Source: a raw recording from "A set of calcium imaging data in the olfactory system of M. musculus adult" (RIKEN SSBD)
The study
The authors use in vivo two-photon GCaMP imaging at several stages of the mouse olfactory system (sensory neuron cell bodies, their axon terminals in glomeruli, mitral/tufted cells) to compare activity during nasal airflow and during odors at several dilutions.

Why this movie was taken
It is one trial of many, from a series with acetophenone (1:100, read from the file label), and was not chosen for what it shows. A tracheotomized mouse expresses GCaMP3 (brighter when calcium rises) in olfactory bulb mitral/tufted cells; that these are dendrites in glomeruli is inferred. Artificial sniffing, one cycle per 0.6 s, is also inferred. Exposure lasts 12 s; its time was not recorded, and onset near 55 s (so end near 67 s) is inferred from other trials. Both panels show the same 417 x 24 µm strip, 0.66 µm per pixel. Top: fluorescence (gray). Bottom: dF/F against the 48-53 s mean: black no change, red +30%, yellow +80%, white +150% or more, blue -25%, cyan -50%. 267 frames, 0.105 s apart, each the mean of 3 scans, cover 48.0-75.9 s of an 81 s recording. The dF/F is blurred (4 µm); motion and bleaching are uncorrected, so tissue shifts can mimic signal changes.

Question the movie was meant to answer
Does fluorescence in this strip change around the odor exposure or with the sniff cycle, and if so where, when and in which direction?

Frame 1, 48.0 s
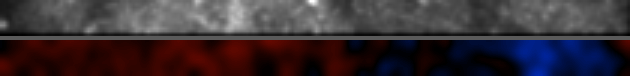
Mitral and tufted cells are the output neurons of the olfactory bulb. Each typically sends one apical dendrite into a single glomerulus, where axons of sensory neurons sharing one odorant receptor release glutamate onto it, while periglomerular and other interneurons provide inhibition. GCaMP3 here reports calcium in these cells, probably in their glomerular tufts: the strip shows mottled neuropil in broad patches separated by dimmer gaps, and at 417 µm it could cross several glomeruli. Because the mouse is tracheotomized, nasal airflow is decoupled from breathing. In other work, airflow alone drives sensory axons in about half of glomeruli through mechanosensitive sensory neurons [PMC13116878], so the experiment can ask how acetophenone changes a rhythm that airflow may already impose, by adding excitation, suppressing it or shifting its timing.

The odor is probably still about 7 s away, yet calcium is not uniform. The dendrites in one half of the strip sit about 5-10% above their baseline mean, while a patch tens of micrometres wide near the opposite end, plausibly one glomerulus, lies roughly 10-15% below its own. That patch may be in the trough of a sniff-locked cycle that its neighbours do not share in phase. One frame cannot establish a rhythm, and slow drift or tissue movement could also produce the offset.

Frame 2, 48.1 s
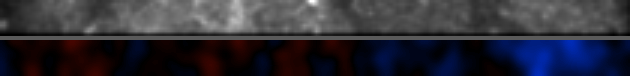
Fluorescence in the mitral/tufted dendrites that sat above baseline has slipped back to about baseline within 0.1 s, leaving only scattered weakly positive spots. The patch near the other end stays about 10-15% below its mean, and the neighbouring dendrites are slightly lower too.

If this is calcium, the dendrites are probably extruding and buffering it as glutamate drive wanes late in a sniff cycle. But GCaMP3 typically decays over several hundred milliseconds, so a drop of roughly 5% in one frame, shared across what may be several glomeruli, could equally be a small focus shift or frame-to-frame fluctuation. The persistent low patch argues against a purely one-frame fluctuation there, though it does not separate a sniff trough from slow drift. A return of the signal about 0.6 s after this fall, and again each cycle, would favour airflow drive. The odor is probably still seconds away, so this cannot yet be read as an acetophenone response.

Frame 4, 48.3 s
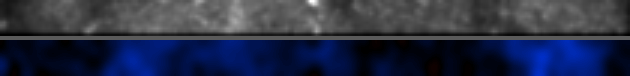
Calcium in the mitral/tufted dendrites of the central stretch keeps falling, from about 7% above its mean at 48.0 s to roughly 8% below. The fall continues over successive samples, so the one-frame fluctuation considered earlier becomes less likely. At the far end of the initially brighter half it follows the same time course but stops just below baseline, so those dendrites probably carry a weaker version of the same signal. A decline over about 0.3 s suits calcium clearance and GCaMP3 unbinding after a burst of glutamate input, perhaps as a sniff cycle's airflow drive ebbs.

The fall is not shared everywhere: the dendrites between this stretch and the low patch stay within a few percent of baseline, and the patch itself holds 10-15% below. That argues against a uniform brightness change and is what glomeruli with different airflow drive could produce, though tilting or sliding tissue could too. The low patch has shown no recovery for about 0.3 s, half an inferred cycle; the next few tenths of a second should show whether it rebounds.

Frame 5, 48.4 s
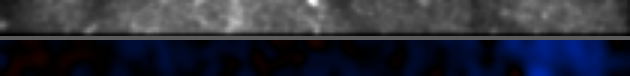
Calcium in the dendrites that had been falling is back near baseline within one sample, a rise of about 6% in the central stretch, and the far end now has weakly positive spots. A new burst of glutamate from sensory axons could do this, since GCaMP3 can brighten faster than it dims, and a trough about 0.3 s after the first, brighter sample would fit a 0.6 s airflow cycle. One dip cannot yet exclude a small tissue movement.

The low patch still sits about 10% below its mean, with at most a slight easing, while the dendrites beside it do not change. A patch that stays low while its neighbours rebound probably reflects something slower than one sniff, such as drift or a lasting shift in excitation or inhibition.

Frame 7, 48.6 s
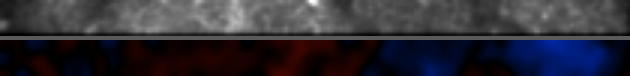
Mitral/tufted dendrites in the middle of the strip, including much of the initially brighter half, rise to about 5% above their mean by 48.5 s and mostly hold there at 48.6 s. Sensory axons may be releasing another burst of glutamate as airflow returns: a high at 48.0 s, a dip and a new high about 0.5-0.6 s later fit the inferred cycle, but one repetition is not a rhythm. Movement contributes too. At 48.5 s small bright structures near the far end brighten or dim in opposite directions, then largely reverse, while the broad central rise outlasts them.

The increase stops near the dimmer gap in the neuropil. Beyond it the dendrites stay within about 5% of baseline, possibly because a different glomerulus receives weaker airflow drive.

The low patch remains about 10% down after a full inferred cycle, so the sniff-trough reading in the first note now looks unlikely; slow drift or sustained inhibition fits better.

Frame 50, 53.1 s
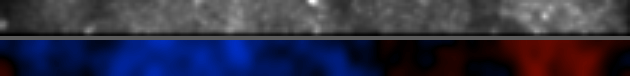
Airflow now clearly paces the mitral/tufted dendrites of the central stretch, well before the odor is thought to start. Their calcium has peaked about every 0.6 s since 48.6 s, swinging from roughly 5-10% below to 5-15% above its mean, and at 53.1 s it is in a trough near -10%. Regular glutamate release from airflow-sensitive sensory axons, followed by calcium clearance, would produce this. The far-end patch follows in step at about half the size and has slid to around 5-7% below its mean. The dendrites beyond the dimmer gap show almost no such rhythm. Movement of the tissue with each cycle is only about 0.1 µm and would not easily spare that patch, so different glomeruli probably receive different airflow drive.

The low patch recovered quickly, from about 10% below its mean at 48.6 s to 8% above by 49.0 s. Since then it has drifted slowly between about -6 and +10% without a 0.6 s rhythm, and it is near +10% now. Its bright spot sharpened as it recovered, so a small focus change probably helped, though slow changes in excitation or inhibition within that glomerulus are possible. Neither change can be credited to acetophenone.

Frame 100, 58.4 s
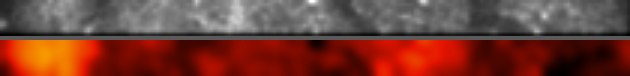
Acetophenone has switched on mitral/tufted dendrites in three glomerulus-sized patches, probably by driving receptor-matched sensory axons that release glutamate onto them. The former low patch and the patch beyond the dimmer gap rise from 55.4-55.5 s, and the far-end patch about 0.1 s later. The first two exceed their means by about 110% at 56.0-56.3 s, the far-end patch by about 75% shortly after. All three stop sharply at gaps in the neuropil, which tissue movement would not readily produce.

The patches then part ways. The former low patch responds briefly: by 57.9 s it has fallen to 10-20% above its mean, and by 58.4 s to below 10%. The patch beyond the gap is weakening, now cycling between roughly 30 and 70%, while the far-end patch still cycles between about 35 and 75%. Receptor adaptation or presynaptic inhibition could act at different speeds in different glomeruli; glutamate imaging elsewhere shows both adapting and sustained glomeruli [PMC8059884].

Sniffing paces the two lasting responses, but the patch beyond the gap peaks about 0.2 s, a third of a cycle, before the far-end patch. The central stretch keeps its airflow rhythm in step with the far-end patch and rides about 15-20% above its mean, probably a weaker odor response of its own. Receptor affinity or local inhibition could set these delays.

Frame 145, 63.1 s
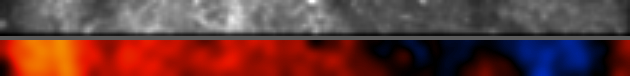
Mitral/tufted dendrites in the responding patches have diverged, although the odor probably lasts another 4 s. Those in the far-end patch stay strongly active, averaging about 50% above their mean and cycling between about 30 and 55% by 63 s, so sniffing still brings stimulus. Those beyond the dimmer gap have lost their response gradually, by roughly a third each second: about 35% at 59 s, 13% at 61 s and close to baseline now, their sniff cycle shrinking with it. Such a smooth decline suits receptor adaptation in their sensory axons or presynaptic inhibition of glutamate release; growing local inhibition is also possible.

The dendrites between the far-end patch and the gap rise with it on each sniff, from near baseline at 62.7-62.8 s to about 25% at 63.0 s. Airflow moved them at the same period before odor, with smaller swings around a lower mean, so odor probably adds sustained drive there. The patch just across the gap shows almost no such swing, which makes a focus shift a weaker explanation.

The former low patch crossed below its mean by about 60 s, after its brief odor response, and is now about 10% down. Inhibition or spent sensory drive could leave such an undershoot, but it was equally low at 48 s and its bright spot blurs here, so drift is as likely.

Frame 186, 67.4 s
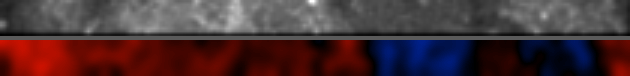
Calcium in the far-end patch's mitral/tufted dendrites has weakened, probably before or just as the odor ends. It averaged about 40% above its mean until 65 s, then fell to about 20% by 67 s, cycling between about 15 and 25%, and only weakly stands out from its neighbours. The central dendrites still swing from near baseline to about 20% with each sniff, so stimulus probably still arrives. Receptor adaptation or accumulating inhibition in that glomerulus could therefore explain the decline better than odor removal, though the inferred end time is too uncertain to decide.

The dendrites beyond the dimmer gap have gone from response to undershoot, crossing baseline near 63.5 s and then staying about 5-8% below their mean throughout the sniff cycle. Their sharp borders suggest glomerulus-specific suppression, perhaps lingering inhibition or adapted sensory axons that release less glutamate than at rest; the dip is small enough that drift could contribute.

The former low patch is mostly 5-10% below its mean but returns briefly to baseline when its bright spot sharpens, as near 67 s. Small focus changes therefore explain at least part of its low level.

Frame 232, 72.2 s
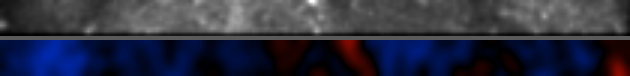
Acetophenone drive ends in this interval. Between 67.4 and 68.1 s calcium in the far-end patch's mitral/tufted dendrites falls from about 20% above their mean to below it, as sensory axons stop releasing odor-driven glutamate and calcium clears. The central dendrites lose their 15% elevation at the same time, then keep swinging from about 10% below to 5-10% above with every sniff, so airflow input continues.

The far-end patch sinks to about 13% below its mean near 70 s and remains 7-13% down, barely following the rhythm. Before odor it moved about half as much as the centre; now it moves about a quarter as much. Desensitized sensory axons releasing less glutamate, or lingering inhibition, could explain this. In other work suppressed calcium in these dendrites nearly always came with suppressed glutamate input [PMC8059884], which favours reduced sensory release.

The patch beyond the gap also remains about 7% down, so both lasting odor responders now undershoot. The former low patch is about 5-10% down as well, and focus drift or bleaching may add to these dips. Uniform bleaching alone would not spare the central dendrites.

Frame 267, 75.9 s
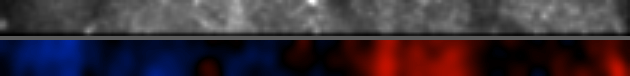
Airflow still paces the mitral/tufted dendrites about 8 s after the odor response ended. In the central stretch, calcium climbs from about 6% below its mean at 75.4 s to 12% above at 75.6 s, then falls just below again by 75.9 s, as it has done every 0.6 s since the odor. The fast rise and slower fall fit a burst of glutamate followed by calcium clearance.

The far-end patch eased to near baseline around 74.9 s but is about 10% down again, separated from the central swing by the neuropil gap. Desensitized sensory axons or lingering inhibition could keep its drive weak, though slow drift could set the low level.

Dendrites beyond the dimmer gap have reversed their undershoot. They climb steadily from about 7% below their mean at 72 s, through baseline near 74 s, to about 15% above now, with almost no sniff cycle. The same slow rebound appears at the same time in three repeat trials of this field, so a chance focus change is unlikely. Returning glutamate release or release from inhibition is probable, which makes the undershoot after odor more likely to be real suppression there. The former low patch is back near baseline.

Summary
Sensory axons release glutamate onto mitral/tufted dendrites within glomeruli, and local interneurons shape the resulting calcium. Before odor, calcium in the central stretch already rose and fell every 0.60 s by about 7% either side of its mean, with a weaker in-step rhythm in the far-end patch and almost none beyond the dimmer gap, as airflow drive of only some glomeruli would produce. From 55.4-55.7 s, three bounded patches switched on. The former low patch reached about 110% above its mean at 56.1 s and was nearly back by 58.4 s. The patch beyond the gap also reached about 110%, then faded smoothly to baseline by about 63 s. The far-end patch rose by about 75%, lasted through the exposure, weakened after 65 s and collapsed between 67.4 and 68.1 s. The central stretch stayed about 15% up, still cycling, until the same moment. Afterward the far-end patch sank to about 13% below baseline and the patch beyond the gap to about 8% below; the latter rebounded to about 15% above by 75.9 s. The central airflow rhythm continued to the end.

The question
Yes, on both counts. Fluorescence rises around the odor in three sharply bounded patches: brief in one (about 55.4-59 s), fading in another (55.5 to about 63 s), sustained in the third (55.6 to 68 s), with a weaker sustained rise in the central stretch. Three repeat trials of this field show the same patches and order, rising at 55.2-55.5 s and ending near 68 s, so an acetophenone response is far likelier than movement, although odor time was not recorded. Fluorescence also follows a 0.60 s cycle before, during and after odor in the central stretch, in every trial, and in the far-end patch and the patch beyond the gap mainly during odor. Without a sniff record, locking to airflow is inferred from the period. Decreases after odor are small; they recur in the far-end patch and beyond the gap, but slow drift affects the former low patch.

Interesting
1. Three patches, probably different glomeruli, respond to one odor for about 3, 8 and 12 s. The difference is secure, as it recurs in three repeats; its cause is unknown. Elsewhere, evidence points both to adaptation in the nose [PMC4585128] and to adaptation within the bulb [PMC8474650]. Imaging sensory axons and mitral/tufted dendrites together, with GABA-B receptors blocked, would separate these.

2. During odor the patch beyond the gap peaked about 0.2 s, a third of a cycle, before the far-end patch, in all four trials. The far-end and central dendrites shared nearly the same phase in air and in odor, whereas the early patch had almost no airflow rhythm. Odor and airflow might therefore set different timings in different glomeruli, a possible timing code. The delay is fairly secure, its meaning a guess. Recording airflow and varying sniff rate and concentration would test it.

3. After odor, two responding patches undershot; the far-end patch followed airflow less than half as strongly as before, and the patch beyond the gap later rebounded without a sniff cycle. Desensitized axons or lingering inhibition, then recovery, might explain this. Confidence is moderate, because the pattern recurs but drift is uncorrected. A calcium-independent label, blank trials, longer recordings and brief test puffs after odor would help.

